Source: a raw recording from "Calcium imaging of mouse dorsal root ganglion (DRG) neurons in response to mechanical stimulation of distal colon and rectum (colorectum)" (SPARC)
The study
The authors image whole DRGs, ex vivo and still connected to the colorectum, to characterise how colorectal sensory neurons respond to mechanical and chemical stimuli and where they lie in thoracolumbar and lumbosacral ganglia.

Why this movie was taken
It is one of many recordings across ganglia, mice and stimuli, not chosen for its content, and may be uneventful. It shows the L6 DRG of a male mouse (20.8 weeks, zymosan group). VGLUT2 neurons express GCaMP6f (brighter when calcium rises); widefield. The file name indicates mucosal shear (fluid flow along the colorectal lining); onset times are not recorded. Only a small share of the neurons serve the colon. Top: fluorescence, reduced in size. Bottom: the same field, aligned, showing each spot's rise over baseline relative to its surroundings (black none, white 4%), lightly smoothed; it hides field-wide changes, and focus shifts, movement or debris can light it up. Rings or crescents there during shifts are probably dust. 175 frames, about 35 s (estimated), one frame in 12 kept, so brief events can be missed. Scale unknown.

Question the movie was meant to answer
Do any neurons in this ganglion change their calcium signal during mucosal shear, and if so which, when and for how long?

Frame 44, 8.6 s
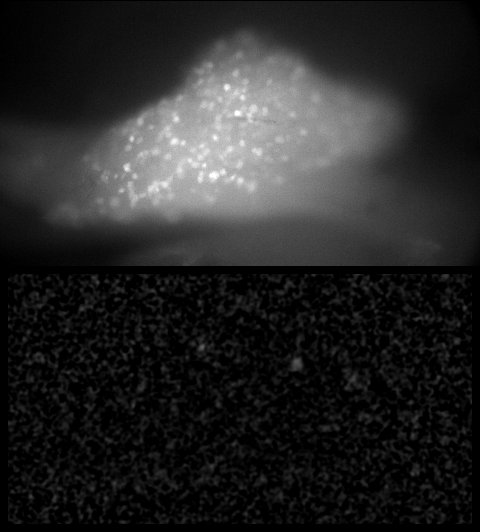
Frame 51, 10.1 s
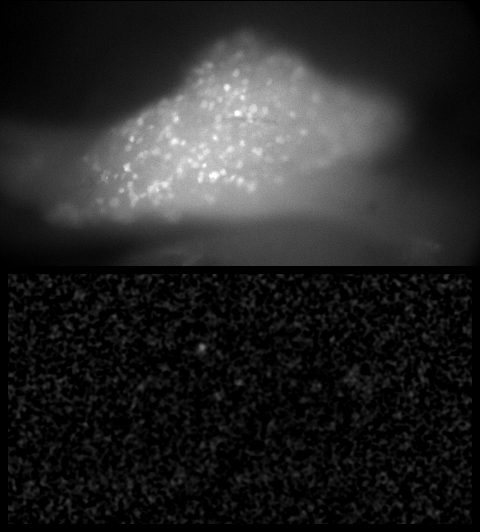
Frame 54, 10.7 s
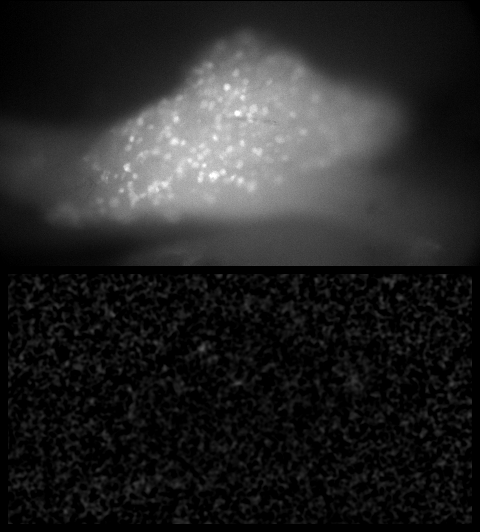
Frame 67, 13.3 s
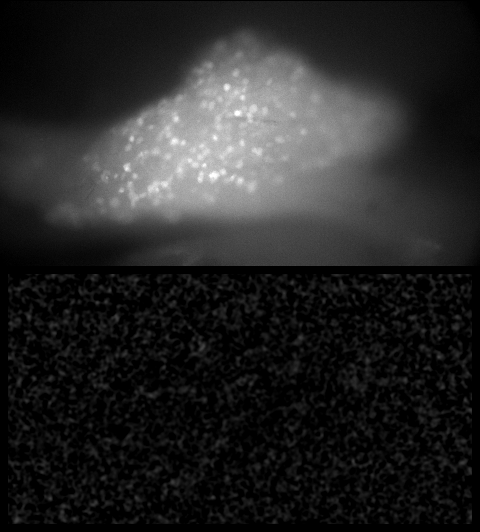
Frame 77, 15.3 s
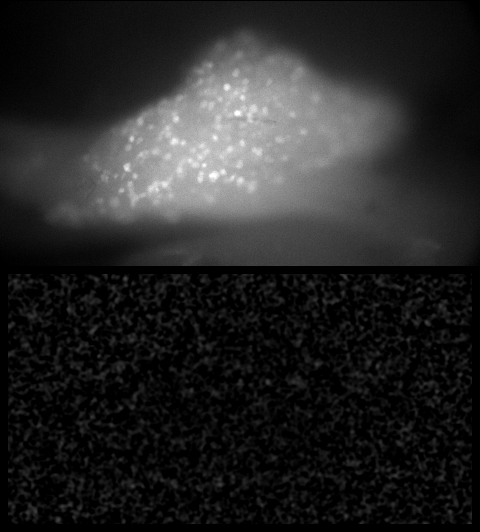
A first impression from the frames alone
Source beside the fibre is active in bouts that end in a plateau of about 13 s. Seen: bouts at about 6-8, 14.5-15.5 and 17.5-19.7 s, then a step up at about 20.3 s, a stepwise climb, a plateau, and gradual dimming from about 33.5 s. The later gaps are shorter than the first, and the last episode is the longest and strongest in the movie. Established: summed calcium from repeated spikes can climb and plateau; a single GCaMP6f transient would end much sooner. Inference: one source may pass from intermittent to sustained firing, through sensitisation, loss of a brake on excitability, mechanical irritation by the fibre, or slow failure of calcium clearance. Four episodes do not prove a trend.

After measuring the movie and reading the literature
Gut-ganglion spot: brief bouts, then long signal
One small spot, probably a sensory nerve cell, brightens in three short bouts and then stays bright for about 15 seconds, past the likely end of fluid flow through the gut, but this was seen once, in one recording, and its cause is untested.

What could not be tested comes first: flow times were not logged, shear was not repeated at this layer, and spikes cannot be seen at 5 frames/s. The cause of this signal is therefore open.

What is seen: one small spot in one L6 recording brightens in three bouts (6.4, 14.9 and 18.7 s) and then stays bright from about 20.3 s until the file ends, dimming from about 31 s. Its position holds to 0.3 pixel and its width is steady. None of 185 other bright points reaches its weakest bout or its plateau. The slow part of the trace does follow a gradual loss of sharpness (r -0.80), which counts against it. The bouts do not (0.04), and the touching soma is unchanged, so a local calcium signal remains by far the better reading.

The first description needs changes. A probable event at 1.8 s breaks the simple story of shortening gaps. The signal sits at the rim of the visible soma, in a small neighbour or part of that soma.

Could the processing have made it? The lower panel clips falls and smooths, so its empty gaps exaggerate silence. The top panel, as deposited but reduced in size, shows the same course. Size reduction can merge neighbours. Keeping one frame in 12 can hide fast spikes but would not create changes lasting seconds at one point.

The plateau is best explained by repeated firing: the first bout decays in about 1 s, and the group reports 1-2 s signals that add up above 0.5 Hz. Slow calcium clearance is not excluded.

Movement-driven traces in the other L6 shear movie suggest flow from about 5.5 to 27 s, with shifts at similar times here. If that holds here, bouts began soon after onset and the signal outlasted flow by about 8 s. The spot is silent during distension, in a test shown able to detect these bouts. This resembles mucosal afferents, but those are described as silent at rest with brief bursts. Spontaneous firing is a strong rival.

Sensitisation is not supported by one cell in one run. The dark fibre is also present during silence. In two saline movies, 0 of 10 selected sources repeat the full sequence; one has a 17 s plateau, with a focus caveat, and two have a shorter then a longer episode. That sample is too small to say whether zymosan matters.

The nearest paper, PMC6513768, already explains how a plateau arises. Only the order of bouts and plateau, and persistence past the inferred flow, is left as new, in a single source.

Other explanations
1. Spontaneous irregular firing unrelated to flow (about 35%). For: probable 1.8 s event, late plateau. Against: silent through the one 35 s distension movie. One movie cannot exclude it.
2. Flow-evoked sensitisation or loss of an excitability brake (about 8%). For: the last episode is the largest. Against: one cell, one run, no test of threshold; not shown.
3. Slow failure of calcium clearance (about 10%). For: end decline much slower than the bout decay. Against: dips and re-rises suggest renewed input. Not excluded without electrical recording.
4. Focus, motion or debris (about 8%; mainly a risk for the slow plateau). For: slow r -0.80 with sharpness and shifts near 22-27 s. Against: 0 of 185 other peaks brighten alike, the bouts are uncorrelated with sharpness or shift, centre and width are constant, and the touching soma is unchanged. Debris fixed in place yet flickering would be unusual but is not formally excluded.
5. Irritation by the dark fibre (about 3%). For: about 6 px away. Against: fibre present in the distension movie at this layer while the spot is silent.
6. Sub-region of the focused soma rather than a second cell (about 25%; compatible with the main explanation). Blur and unknown scale prevent a decision.

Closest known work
NEAREST: PMC6513768 (opened in part). Same: L6 colorectal neurons, GCaMP6f, shear, ex vivo. It says signals return to baseline in 1-2 s, sum above 0.5 Hz, and beyond 4 Hz accumulated fluorescence stands in for firing rate, which explains a plateau. Left as new: only the order bouts then plateau, and persistence past the inferred end of flow, in one source.
PMC7991386 (opened in part). Same preparation; transients of 1.31 s and raised baseline above 0.5 Hz. No bout-to-plateau cell in the passages read.
PMC6288476 (opened by keyword). Review: mucosal afferents are generally silent at rest and give a brief burst to stroking. Differs: about 15 s of signal and a probable pre-flow event here.
PMC11017743 (opened by keyword). Spontaneous activity in L4 DRG of inflamed mice, GCaMP6s in vivo. Similar in kind; differs in organ, ganglion and indicator.

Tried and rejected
Lyr2 shear as a simultaneous second view: rejected. Finding the source in Lyr2: r 0.03 and 0.14, weak because of defocus. Wide-template r of 0.64 in the distension movie: drift of at most 1.7 grey levels, not bouts. Whole-soma response: rejected. Shortening gaps: not supported. Saline plateau as a general match: narrowed to 1 of 10 sources, T13 (126,330), 17 s; it is broad (FWHM 9.3 px) and correlates 0.74 with sharpness, so it is only a probable neuron. Box-shaped traces that follow movement were used for timing, not counted as neurons. A check returned nothing and was redone as a check. My first wording that nothing elsewhere exceeds 7 grey levels was wrong at bright peaks: the maximum is 8.2.

